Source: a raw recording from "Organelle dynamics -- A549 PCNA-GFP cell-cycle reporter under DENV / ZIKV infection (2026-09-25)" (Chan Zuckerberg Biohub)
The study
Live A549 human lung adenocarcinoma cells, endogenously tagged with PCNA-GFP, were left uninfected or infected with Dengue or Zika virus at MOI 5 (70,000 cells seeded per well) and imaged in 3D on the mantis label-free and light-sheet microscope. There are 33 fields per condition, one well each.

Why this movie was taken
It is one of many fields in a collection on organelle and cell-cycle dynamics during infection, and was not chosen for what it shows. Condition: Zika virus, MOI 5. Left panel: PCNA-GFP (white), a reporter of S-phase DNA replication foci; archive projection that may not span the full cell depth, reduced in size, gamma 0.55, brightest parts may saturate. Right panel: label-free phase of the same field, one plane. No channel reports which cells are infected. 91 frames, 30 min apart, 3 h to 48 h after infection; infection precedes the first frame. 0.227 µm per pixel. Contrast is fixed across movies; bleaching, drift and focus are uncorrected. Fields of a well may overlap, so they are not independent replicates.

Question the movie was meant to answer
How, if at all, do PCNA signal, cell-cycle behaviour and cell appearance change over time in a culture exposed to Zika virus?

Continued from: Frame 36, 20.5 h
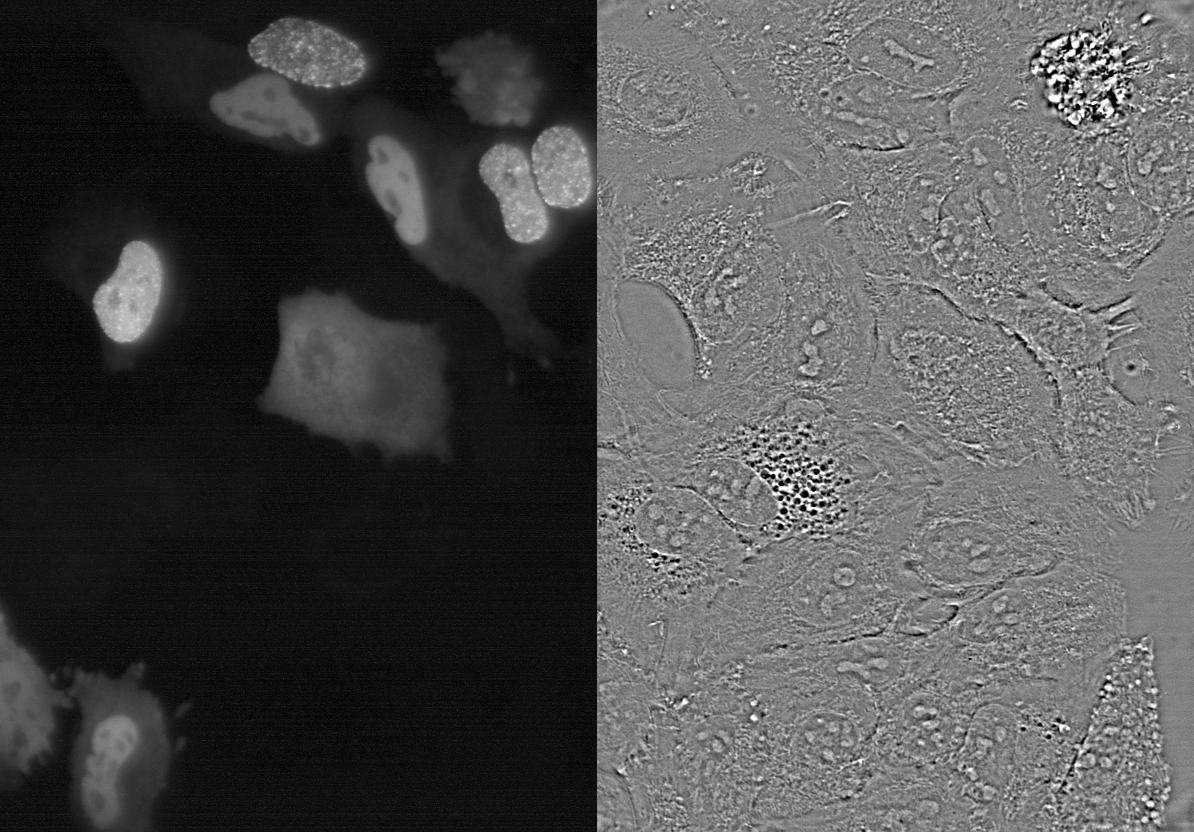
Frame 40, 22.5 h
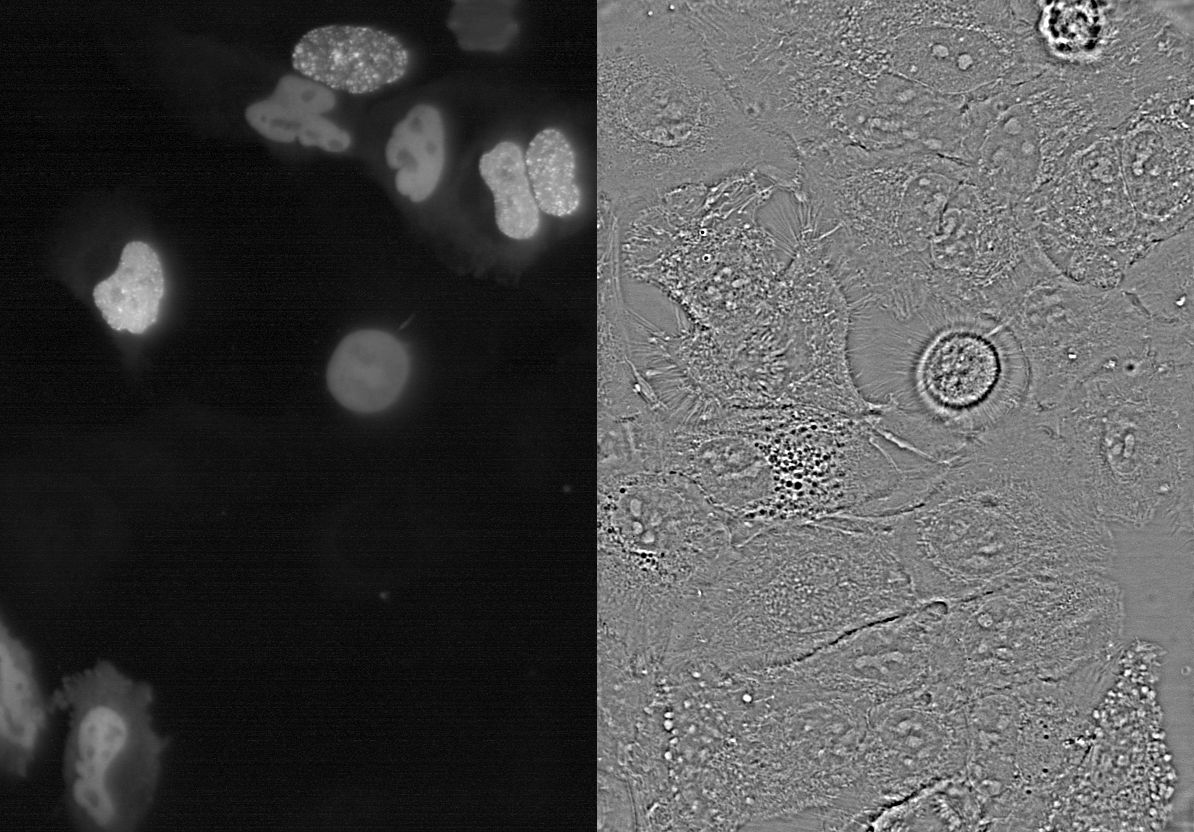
The damaged sister rounds up for mitosis by 21.0 h, confirming the nuclear-envelope breakdown inferred at 20.5 h, and is held by radiating retraction fibres. A faint PCNA-poor band through 22.0 h probably marks chromosomes near a metaphase plate; by 22.5 h the band is less distinct, perhaps with separate darker zones, so anaphase may be starting. It has not cleaved after at least 1.5 h rounded, longer than earlier divisions here. The spindle checkpoint may be waiting for poorly attached chromosomes, plausible given its misshapen nucleus.

The dying upper-edge daughter sheds a bleb-like body at 21.0 h and keeps shrinking without recovering, which supports death about 5.5 h after its birth; the cause is unknown.

Of the two right-edge nuclei, the elongated one, the earlier to start replication, loses most foci by 22.0 h while its partner keeps them. It reaches this diffuse state without the bright, coarse foci that preceded G2 in earlier cells. The near-top daughters' nuclei stay smooth, as in G1, but become deeply lobed.

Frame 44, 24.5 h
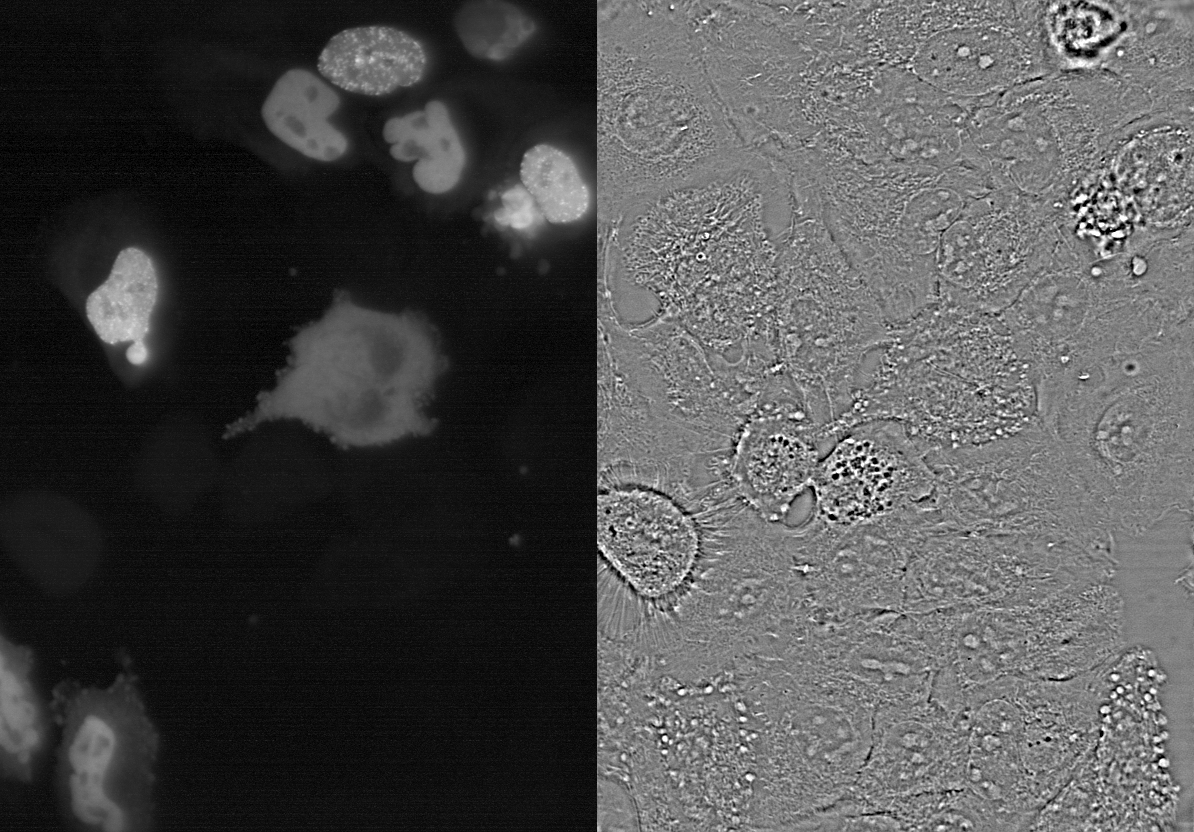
The damaged sister leaves mitosis as two daughters. By 23.0 h a cleft separates them in both channels; as they spread and press together it thins, yet a line still crosses the pair in phase at 24.5 h. Two closely apposed daughters are therefore more likely than furrow regression, though incomplete abscission remains possible. A PCNA-poor zone is distinct in each daughter by 24.5 h, beside mottled areas richer in PCNA that may be the nuclei. These zones could be slow-importing nuclei, or membrane-packed cytoplasm like that beside the upper-edge daughter's nucleus. Unlike earlier daughters, neither builds a nucleus clearly brighter than its cytoplasm.

At the right edge, the elongated nucleus, already mostly free of foci, crumples at 23.0 h and breaks into PCNA-bright, partly ring-like bodies by 23.5 h as its cell contracts and blebs, consistent with apoptosis. The adjoining nucleus stays intact with foci, favouring two separate cells.

The other sister, diffuse with sparse puncta, extrudes a PCNA-bright nuclear bleb by 24.0 h, so nuclear fragility affects both sisters. The droplet-filled cell contracts and then resolves into two profiles, probably dividing. Zika could contribute, but inherited fragility is an alternative for the sisters.

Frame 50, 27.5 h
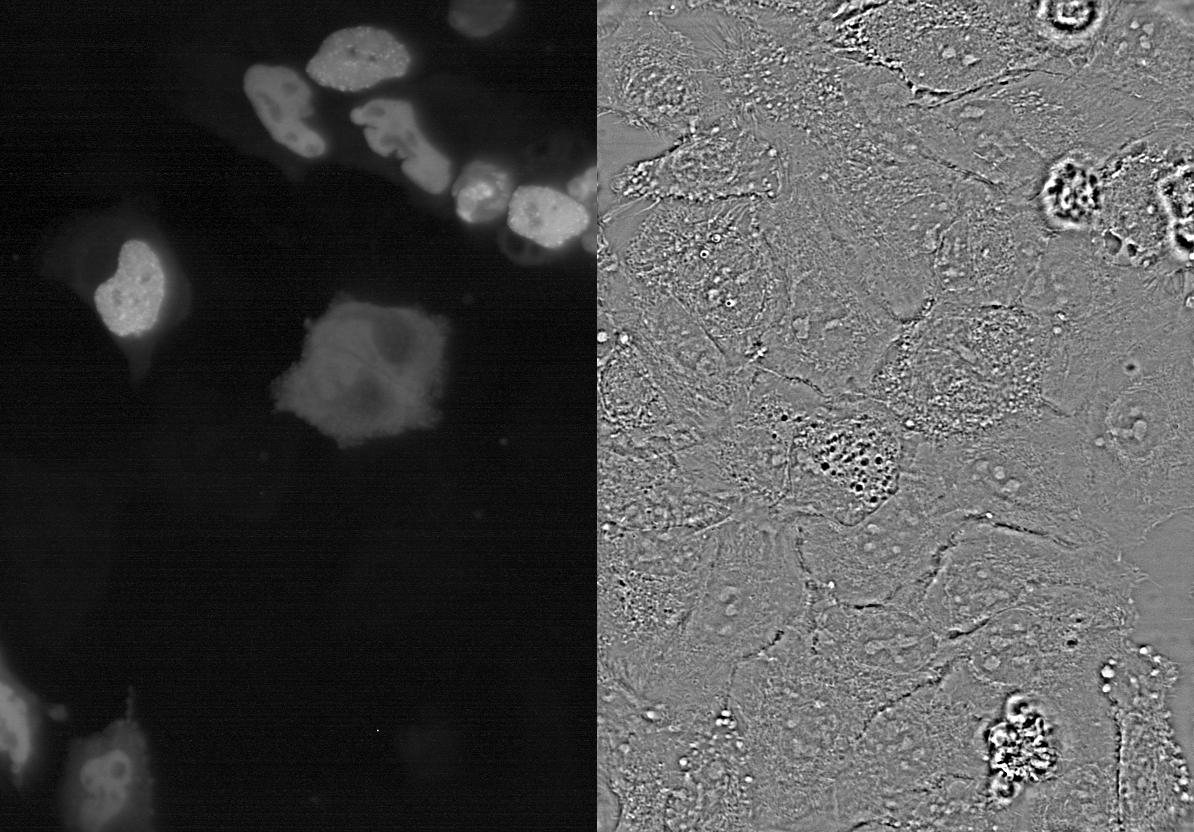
The two daughters of the damaged sister stay spread and tightly apposed. A fine line between them is visible in the PCNA signal at 27.5 h, so completed cleavage remains likelier than binucleation. The PCNA-poor zones persist, with about half the PCNA of adjacent areas, but phase shows granules there and no clear nucleoli. Packed perinuclear membrane now seems likelier than import-defective nuclei. Zika replication compartments in other cells measure 50-300 µm² (PMC10754076), and these zones are near the lower end.

The other sister reabsorbs or sheds its nuclear bleb by 25.0 h. It remains mostly diffuse more than 9 h after losing its foci, with sparse puncta, an enlarged nucleus and no mitosis, whereas other cells here spent about 1-1.5 h in G2. A G2-like arrest is likely.

The right-edge survivor's foci thin out by 25.5 h, and the near-top nucleus loses most of its foci between 26.5 and 27.5 h, so replication is winding down in both. The earlier dying cell rounds into a compact, fragmented body. An untagged cell in the lower sheet contracts into a violently blebbing cluster at 27.0 h and does not recover by 27.5 h, probably a separate apoptosis. The droplet-filled pair flattens, supporting division.

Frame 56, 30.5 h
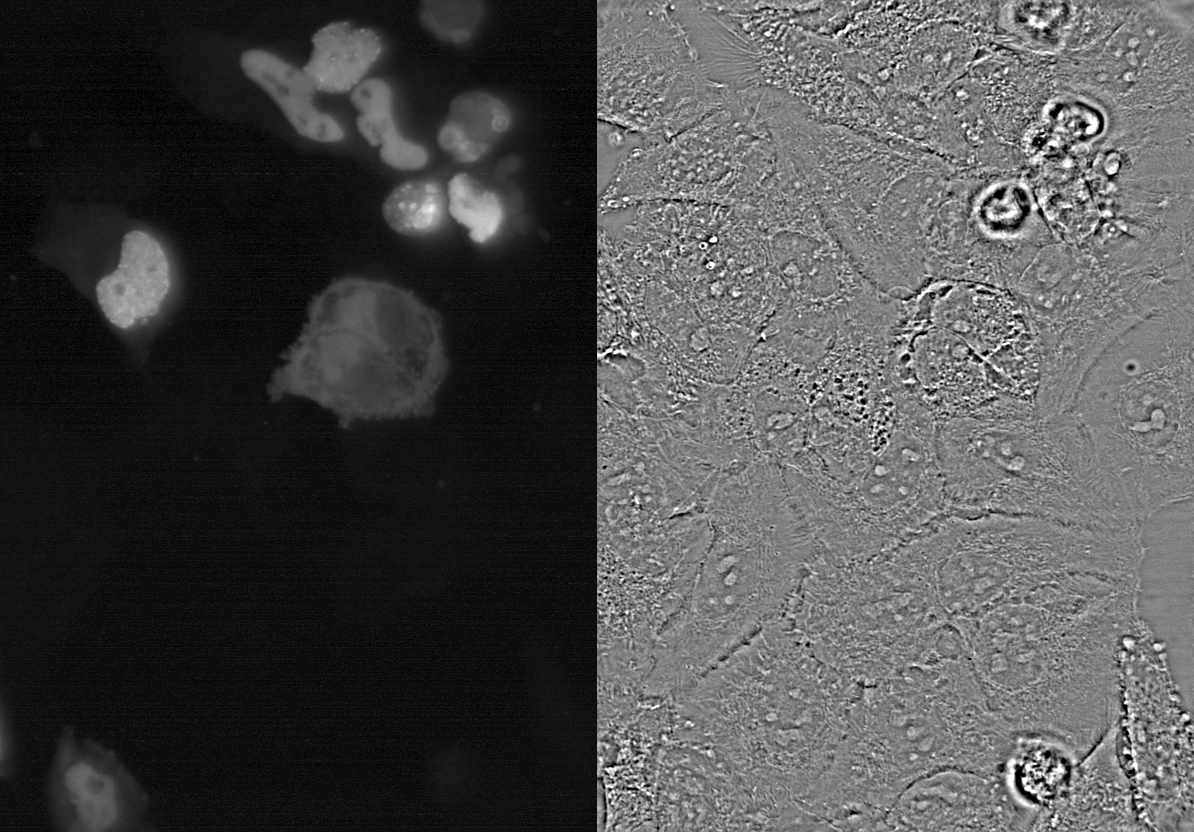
Apoptosis claims another cell that has left the focal stage of S phase. The right-edge nucleus next to the earlier death is nearly smooth, with a few puncta, through 30.0 h while its cell rounds around it, then collapses into a bright, crumpled mass by 30.5 h. Chromatin condensation in a shrinking, blebbing cell is the likely reading, so it probably died after most replication foci had dispersed. A separate PCNA-positive body with ring-like inclusions now lies beside it, probably another dying cell or remnant. The blebbing untagged cell in the lower sheet condenses by 28.5 h and never re-spreads, supporting death. The near-top nucleus becomes almost diffuse.

The damaged sister's daughters draw in their margins after 29.0 h, and a sharp line between them is clear in both channels, supporting two cells. Phase now shows bright nucleoli beside, not inside, the PCNA-poor zones. Those zones are therefore cytoplasmic, probably packed with membrane, and the nuclei hold little more PCNA than the surrounding cytoplasm.

The other sister stays diffuse with sparse puncta, a G2-like state now lasting over 12 h. These deaths cluster locally, and Zika, inherited damage or neighbour effects could each contribute.

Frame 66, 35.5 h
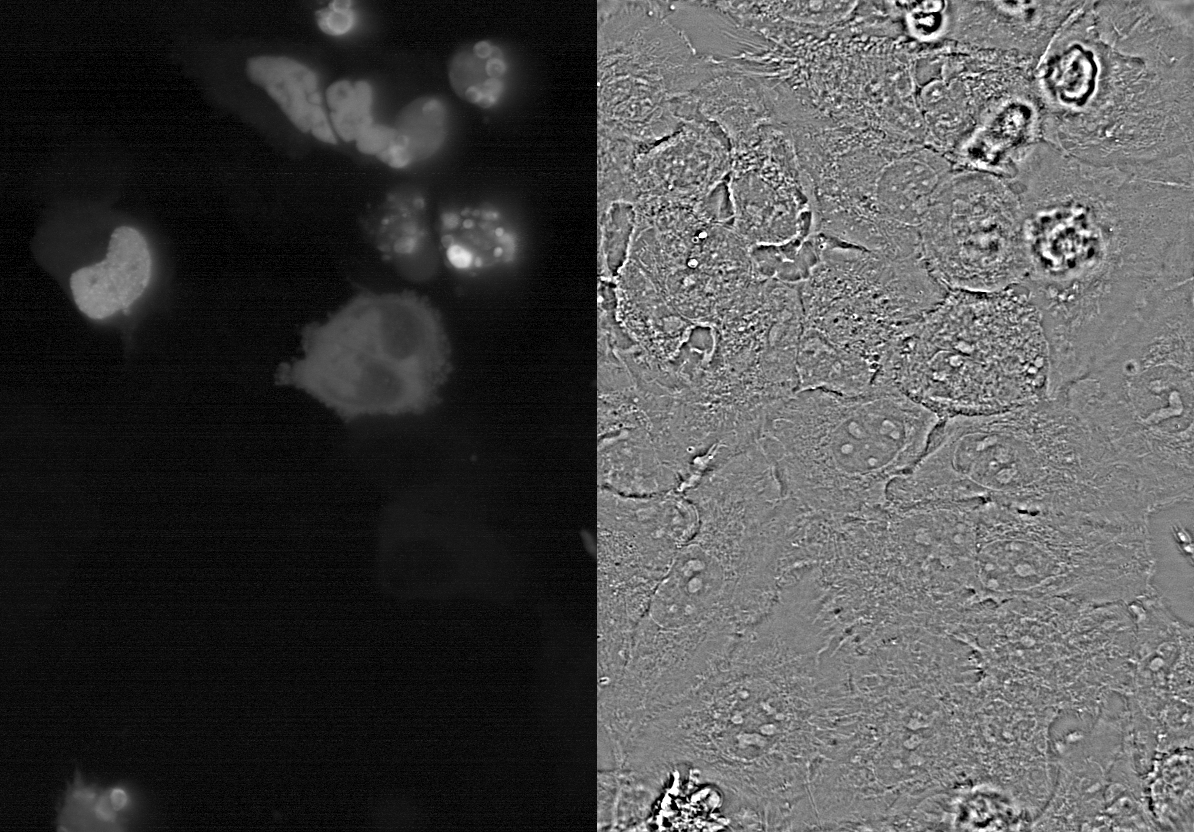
Cell death spreads beyond the recently replicating cells. The near-top nucleus, nearly diffuse with a few puncta, is still intact at 31.5 h but is replaced by compact bright remnants by 32.0 h as its cell blebs, consistent with apoptosis after its replication foci had largely dispersed. At the bottom, a smooth-nucleated cell, probably one of the 16 h daughters, collapses into a blebbing cluster by 33.5 h, so death is less localised than I suggested. The right-edge nucleus crumpled at 30.5 h breaks into PCNA-bright apoptotic bodies. The older body beside it abruptly loses signal and refractility between 32.0 and 32.5 h, probably through secondary lysis.

The damaged sister's daughters remain together, with a curved boundary still visible. In the lower one at 33.5 h, a sharply bounded nucleus with nucleoli sits against the granular PCNA-poor zone, which reaches roughly 100 µm². A Zika replication compartment would fit this size and place, but no viral marker shows it.

The other sister remains diffuse and becomes more indented, still without mitosis more than 17 h after losing its foci. The near-top daughters remain smooth, consistent with prolonged G1. Rising death fits Zika toxicity, but one unmarked field cannot test that.

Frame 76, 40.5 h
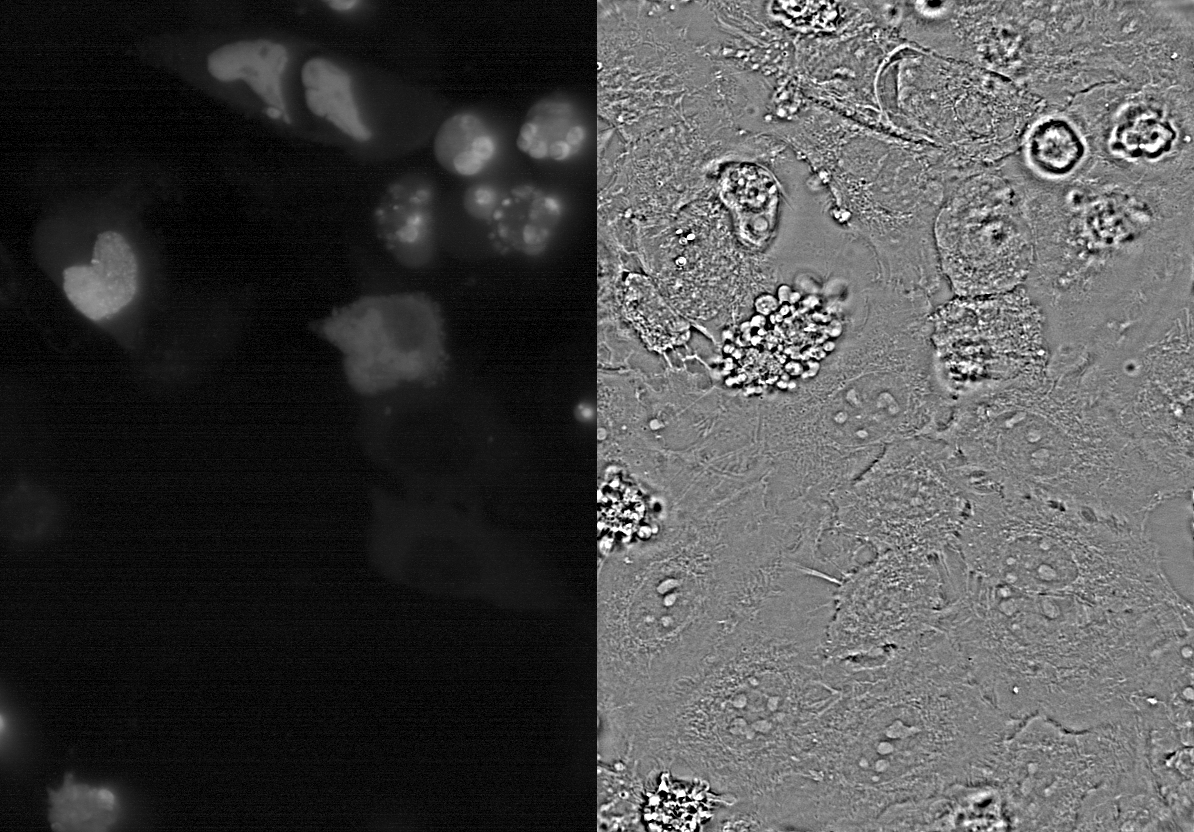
Death now spreads through untagged cells in the upper and left parts of the sheet. A left-edge cell becomes a blebbing cluster by 36.5 h, an upper-left cell contracts at 37.0 h and shrinks to a compact body by 38.0 h, and a large granular cell breaks into bulky blebs by 40.0 h, leaving bare substrate beside it. Apoptosis is likely, though phase alone cannot exclude other lytic death.

The damaged sister's two daughters now behave independently: the lower one contracts and blebs at 38.0 h, bulges as a rounded body by 39.0 h and is partly drawn back by 40.5 h, while the upper one stays spread. This strongly supports two cells. The lower cell's PCNA-poor zone disappears as it contracts; the upper one remains clear.

Division still succeeds in at least one cell: an untagged mid-sheet cell rounds around a central plate at 39.5 h, forms two daughters by 40.0 h and has flattened by 40.5 h. The other sister stays diffuse and more indented, without mitosis; the near-top nuclei stay smooth. Zika toxicity fits the mounting losses, but infection remains unmeasured.

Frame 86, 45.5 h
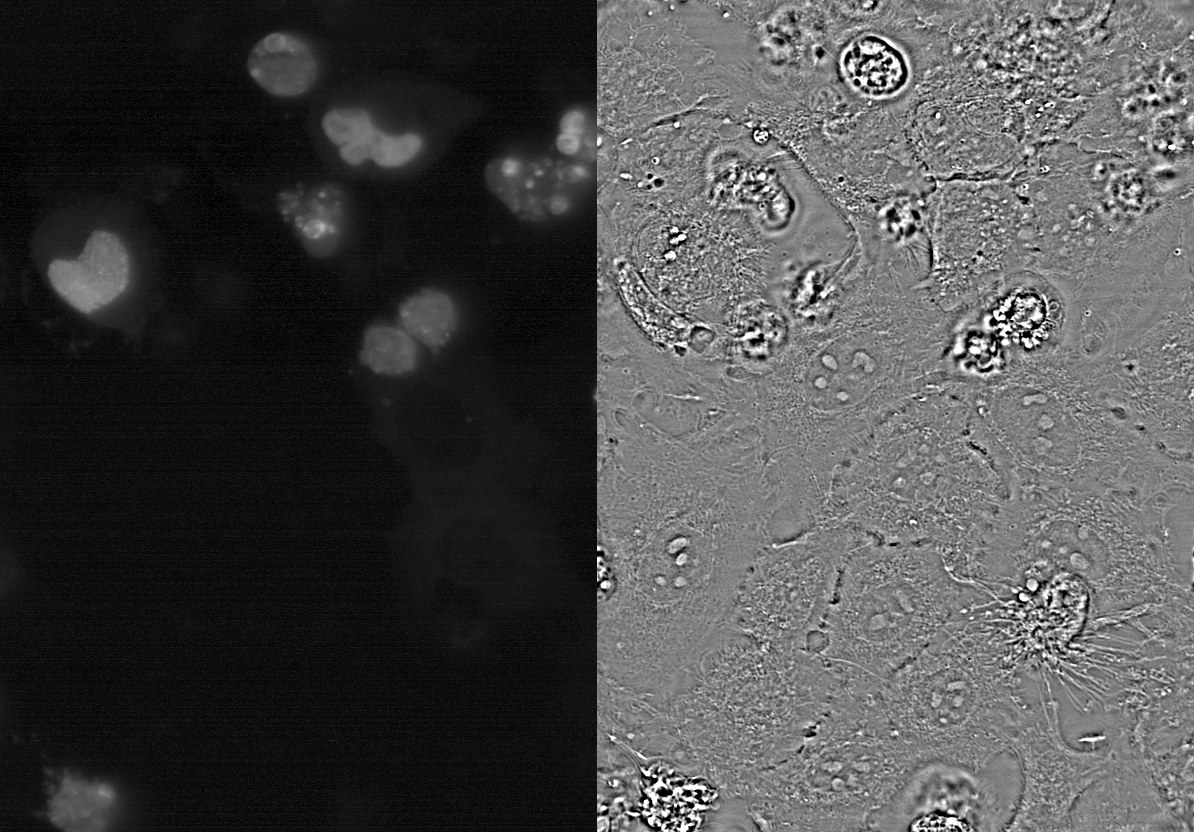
Cell death reaches the pair born in the abnormal mitosis. By 41.5 h they have contracted into separate, touching bodies that PCNA fills throughout, and they stay blebbed and granular to 45.5 h. Their separation agrees with two daughters. The last PCNA-poor zone is lost as the upper cell shrinks, as expected if a membrane-packed region collapsed or mixed with the cytoplasm.

One near-top daughter collapses too. Its nucleus is smooth at 43.0 h, broken into PCNA-bright lobes and blebs at 43.5 h, and part of a compact, rounded body by 44.5 h. No S-phase foci were seen after its birth, so death from prolonged G1 is likelier than mitosis. Its sibling survives with a deeply indented nucleus. The large granular cell resolves into two refractile bodies by 42.5 h, which become granular remnants by 45.0 h, probably through secondary lysis.

Several untagged lower-sheet cells contract within 30-60 minutes, drawing out retraction fibres by 44.5 h. Most re-spread by 45.5 h, while one stays contracted. Shared actomyosin contraction or lost neighbour tension could explain this; contraction alone does not mean death. Zika's contribution remains untested.

